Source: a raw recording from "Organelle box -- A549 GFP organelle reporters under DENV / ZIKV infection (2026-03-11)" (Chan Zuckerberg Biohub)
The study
Live A549 human lung adenocarcinoma cells, each well carrying one GFP-tagged organelle marker, were imaged in 3D every 6 h on a spinning-disk confocal in two uninfected replicate wells, one Dengue-virus well and one Zika-virus well per marker. The collection allows organelles to be compared across these conditions; nobody chose this recording for what it shows.

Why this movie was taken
It is one field of an uninfected control, well A6; 17 control fields (wells A6 and B6) were filmed with this marker. Left panel: GFP-tagged GOLGA2, a Golgi apparatus marker, as the archive's maximum projection, which may not span the whole cell depth; it is reduced in size and shown with gamma 0.7 and fixed contrast, so the brightest parts can saturate. Right panel: label-free phase of the same field, one plane only. No virus was added here, and no infection or nuclear channel is shown. Scale 0.353 µm per pixel. There are only 4 frames, at 0, 6, 12 and 18 h after the first; in the infected wells filming began a few hours after virus addition. Cells can move, divide or detach unseen between frames, and bleaching, drift and focus were not corrected.

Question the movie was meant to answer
What do the GOLGA2 signal and the cells look like over 18 h without infection, as a baseline for the infected wells?

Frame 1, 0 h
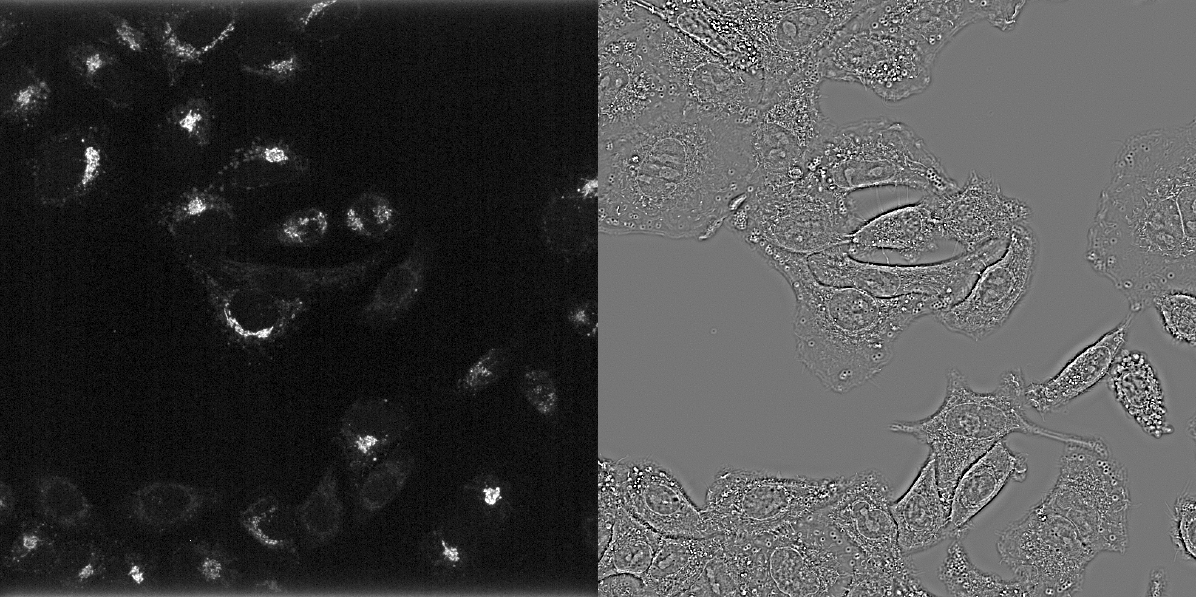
GOLGA2 (GM130) is a matrix protein on the cytoplasmic face of the cis-Golgi, where cargo arrives from the endoplasmic reticulum. From other work, it helps tether incoming vesicles and link stacks into a ribbon, while microtubules and dynein gather that ribbon near the centrosome. In RPE1 cells the ribbon is compact in G1, stretches around the nucleus through S phase and G2, and becomes compact again as daughters leave mitosis [PMC7290758]. Dengue and Zika assemble at the endoplasmic reticulum and mature through the Golgi, so this well asks how much Golgi shape varies without virus.

At the start, most marked A549 cells hold a dense cluster beside the nucleus. At least three hold a curved Golgi along one side of the nucleus instead: one at the lower edge of the central island, one in the upper sheet and one in the lower sheet. Any of these could be in S phase or G2, but nothing here reports the cell cycle. Fainter puncta around several clusters are probably peripheral cis-Golgi elements or transport intermediates. Two small, thick neighbouring cells have patchy Golgi on two sides of the nucleus; they may be recently divided, but no division was seen. Near the right-hand group a granular, thick-edged cell holds separate, weaker puncta. Several cells show only weak diffuse signal around a dark nucleus, perhaps from low tag expression or a Golgi outside the projected depth. Cells form islands with open ground over roughly 40% of the field, leaving room to migrate and divide. Scattered Golgi alone is therefore not evidence of infection.

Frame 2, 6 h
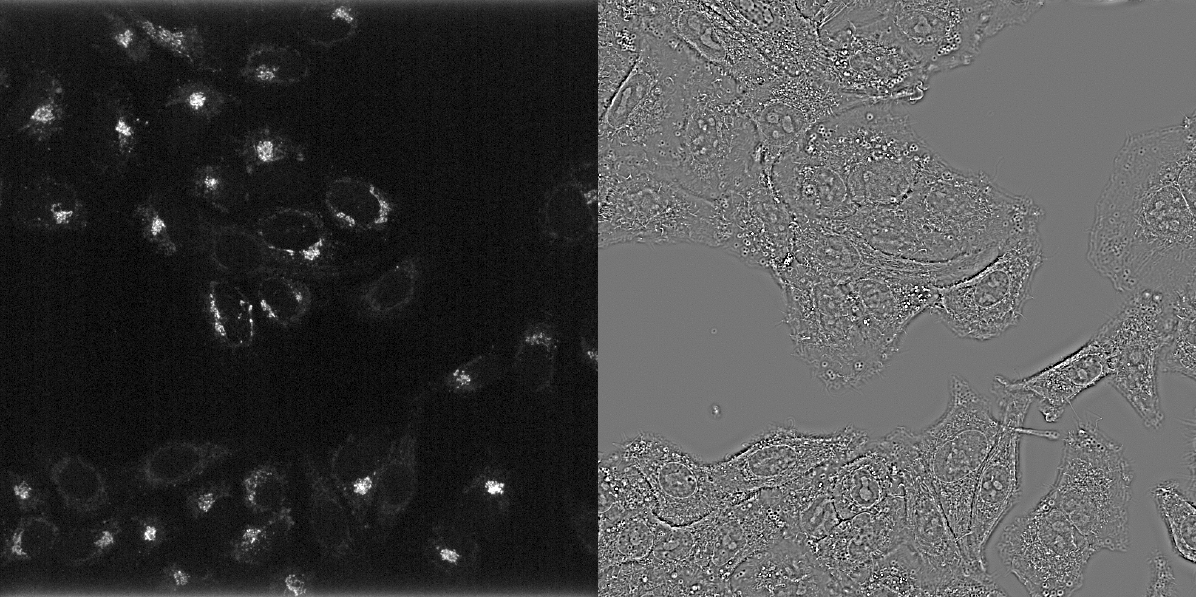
The uninfected cells are reshaping their Golgi as they spread and probably divide. The two small cells with patchy GOLGA2 now have larger, flatter outlines, and phase shows the gap around them closed. One has gathered most of its Golgi into a cluster beside the nucleus, while the other still carries pieces on opposite sides, now set farther apart as the cell flattens. That suits daughters respreading after division, with dynein probably about to draw the pieces together, but an S or G2 cell with its Golgi spread around the nucleus could look similar.

Where one cell at the island's lower edge held a curved ribbon, two adjacent nuclei now sit, each flanked by separate Golgi segments. The dim neighbours are all still there, so that cell probably divided between frames and its daughters have not yet rebuilt a single ribbon. Its earlier curved ribbon fits the extended Golgi seen before mitosis in RPE1 cells [PMC7290758]; a neighbour moving in is the alternative.

Elsewhere, most Golgi remain compact although cells have shifted. In the right-hand group the granular, thick-edged cell has probably flattened and drawn its puncta into a small cluster on one side of the nucleus. In the lower sheet a cell keeps the loose crescent it had at the start, so not every open Golgi is passing through division. The diffuse cell at the island's right edge is still dim, favouring low tag expression over a Golgi outside the projection. Split Golgi thus arise without virus.

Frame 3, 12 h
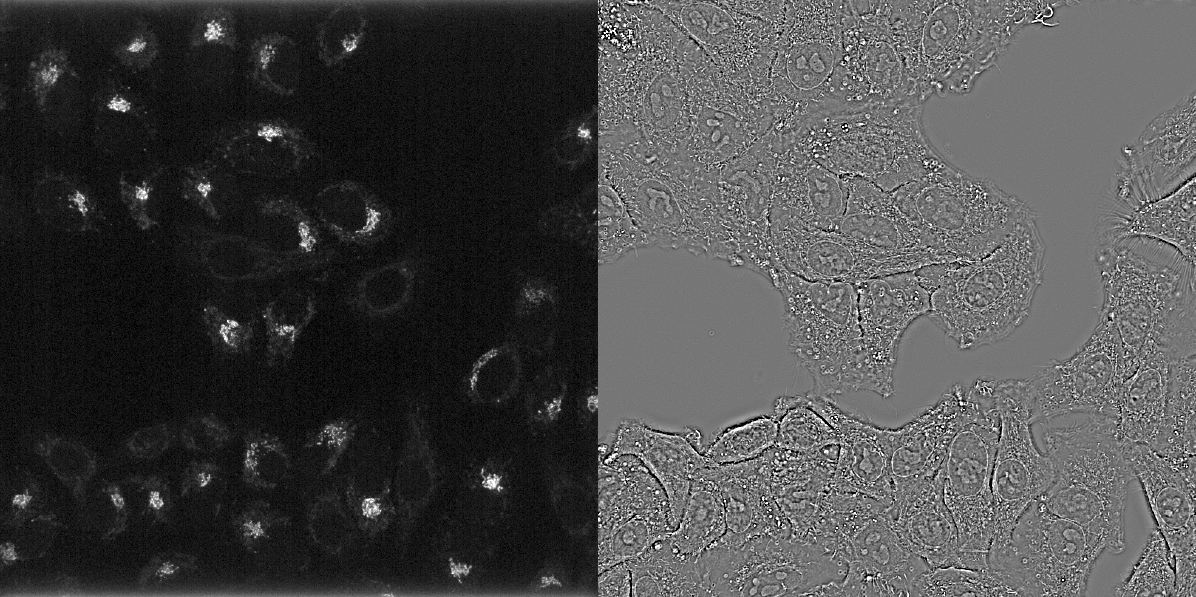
The split Golgi in the central island have been gathered back together. Each of the paired cells at its lower edge now has one dense GOLGA2 cluster beside its nucleus, and the two earlier patchy cells also hold theirs on one side; the spread of these four Golgi has fallen from about 4 to 7 µm to about 3 µm. This fits post-mitotic recovery, with dynein probably drawing elements toward the centrosome, though the divisions themselves went unseen. In the lower pair the clusters face the cell-free gap into which both cells protrude, the same side their probable mother's curved ribbon faced at 0 h. In other migrating cells, Golgi there supply membrane to the leading edge.

The reverse change happens too. In the right-hand group a cell that probably had a compact cluster 6 h ago now has a crescent along its nucleus, and the lower sheet's loose crescent is still open, with another loose Golgi in a cell beside it. Such opening fits progress toward S phase or G2 seen in RPE1 cells [PMC7290758], or simply cell flattening.

Proliferation probably continues: where one elongated, dim cell lay along the lower sheet's margin, two small cells with thick edges and equally weak signal now sit, perhaps daughters inheriting low tag expression. Cells in the right-hand group have also closed gaps, while a retracting neighbour leaves fine fibres. A split uninfected Golgi can therefore become compact within 6 h, while others open or stay open.

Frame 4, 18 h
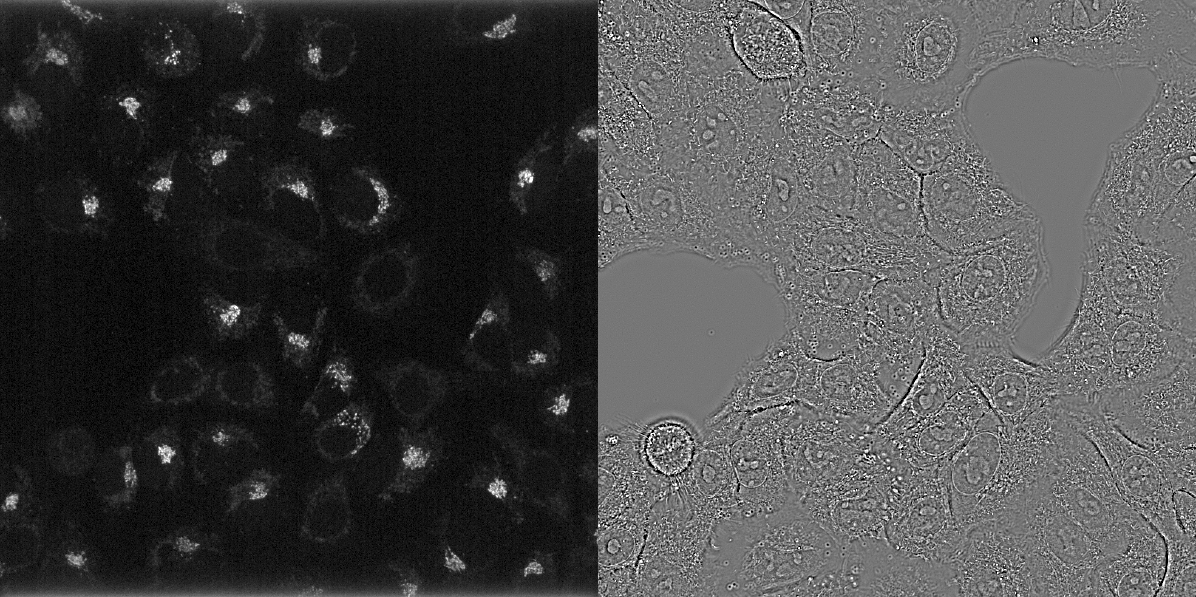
The uninfected cells have closed the middle of the gap between the central island and lower sheet. Open ground is now about 16% of the field, against about 40% at the start. The lower pair keep compact GOLGA2 clusters on the side that faced the opening, now near cells from below, consistent with polarised migration from both sides. The two small dim cells, possible daughters, have flattened and advanced into the gap. They remain about equally dim, supporting inherited low tag expression.

In the upper sheet, an oval, thick-edged cell carries scattered GOLGA2 puncta within diffuse signal. It is probably entering mitosis: in another control field of this well, a cell pinching in two carries the same mix of puncta and haze. In other work CDK1 phosphorylates GM130, which favours importin-alpha binding and blocks the vesicle tether p115 [PMC6754406]; no chromosomes are resolved here. The fully round cell at the lower sheet's margin, ringed by fine retraction fibres, is also more likely dividing than dying. Its weak signal says little, since a dim cell occupied that spot earlier.

One spread cell beside the closed gap holds many separate puncta around half its nucleus. Both nearby cells from which it could descend already had loose Golgi at 12 h, so this may be a lasting open state, or S or G2 extension, rather than a fresh break after division. One of the two formerly patchy island cells has also reopened its cluster into a crescent. Most Golgi stay compact, so isolated scattered Golgi belong to the virus-free baseline.

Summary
GOLGA2 marks the cis-Golgi, which in other work microtubules and dynein hold near the centrosome as a ribbon that breaks up at mitosis and reforms afterward. In RPE1 cells it is compact in G1 and stretches around the nucleus in S phase and G2 [PMC7290758]. At 0 h most marked A549 cells held a compact juxtanuclear Golgi. At least three had a curved one, and two small neighbours had patchy Golgi on two sides of the nucleus. By 6 h those neighbours had flattened, and two adjacent nuclei with split Golgi segments lay where a curved ribbon had been, probably daughters of an unseen division. By 12 h all four of these cells had one compact cluster, so split Golgi had gathered within 6 h, probably by dynein transport. Other Golgi stayed loose or opened from cluster to crescent. Meanwhile the cells spread, migrated and probably multiplied: open ground fell from about 40% to 16% of the field, and by 18 h the central island and lower sheet had joined. At 18 h one oval, thick-edged cell carried scattered puncta and another had fully rounded; mitosis is likely for the first and more likely than death for the second.

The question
The movie answers it partly. All four frames show the same baseline: most marked cells keep a compact Golgi beside the nucleus, a minority have curved, split or scattered Golgi, and some show only weak diffuse signal. Golgi change in both directions within 6 h, and at least one loose crescent lasted 12 h, so neither an open Golgi nor its persistence in one cell signals infection. The typical Golgi spread did not grow over 18 h, here or in two other control fields, and the cells stayed attached with no widespread rounding or loss. In one Zika and one Dengue field from the same set the typical spread rose modestly, but single fields cannot tie that to virus. In other cell lines both viruses expand or disperse GM130 staining by 48 h [PMC8648732]. Gaps of 6 h and no nuclear channel prevent confirmed divisions, and uncorrected bleaching and focus limit intensity comparisons.

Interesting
First, the paired cells at the island's lower edge held their Golgi toward the open gap at 12 h, before it closed by 18 h, and their probable mother's ribbon faced it at 0 h. This may reflect polarised migration; confidence is moderate to low with two cells. Minute-scale imaging with a centrosome marker, with and without Cdc42 inhibition, would test whether Golgi orientation precedes advance.

Second, dim cells stayed dim, including one at the island's right edge in all four frames and a likely daughter pair at 12 and 18 h. Heritable low tag expression or tag loss is plausible, with moderate confidence; part of the glow may be autofluorescence. Sorting dim cells, regrowing them, genotyping the tag and staining GM130 would separate these.

Third, at 18 h a spread cell beside the closed gap had many separate puncta around half its nucleus. Nearby cells that could be its precursor already had loose Golgi at 12 h, so a lasting open state or S or G2 extension is as likely as recovery from division; microtubule disruption or stress remains possible, and confidence is low. Tracking with cell-cycle, DNA and tubulin markers would tell these apart.

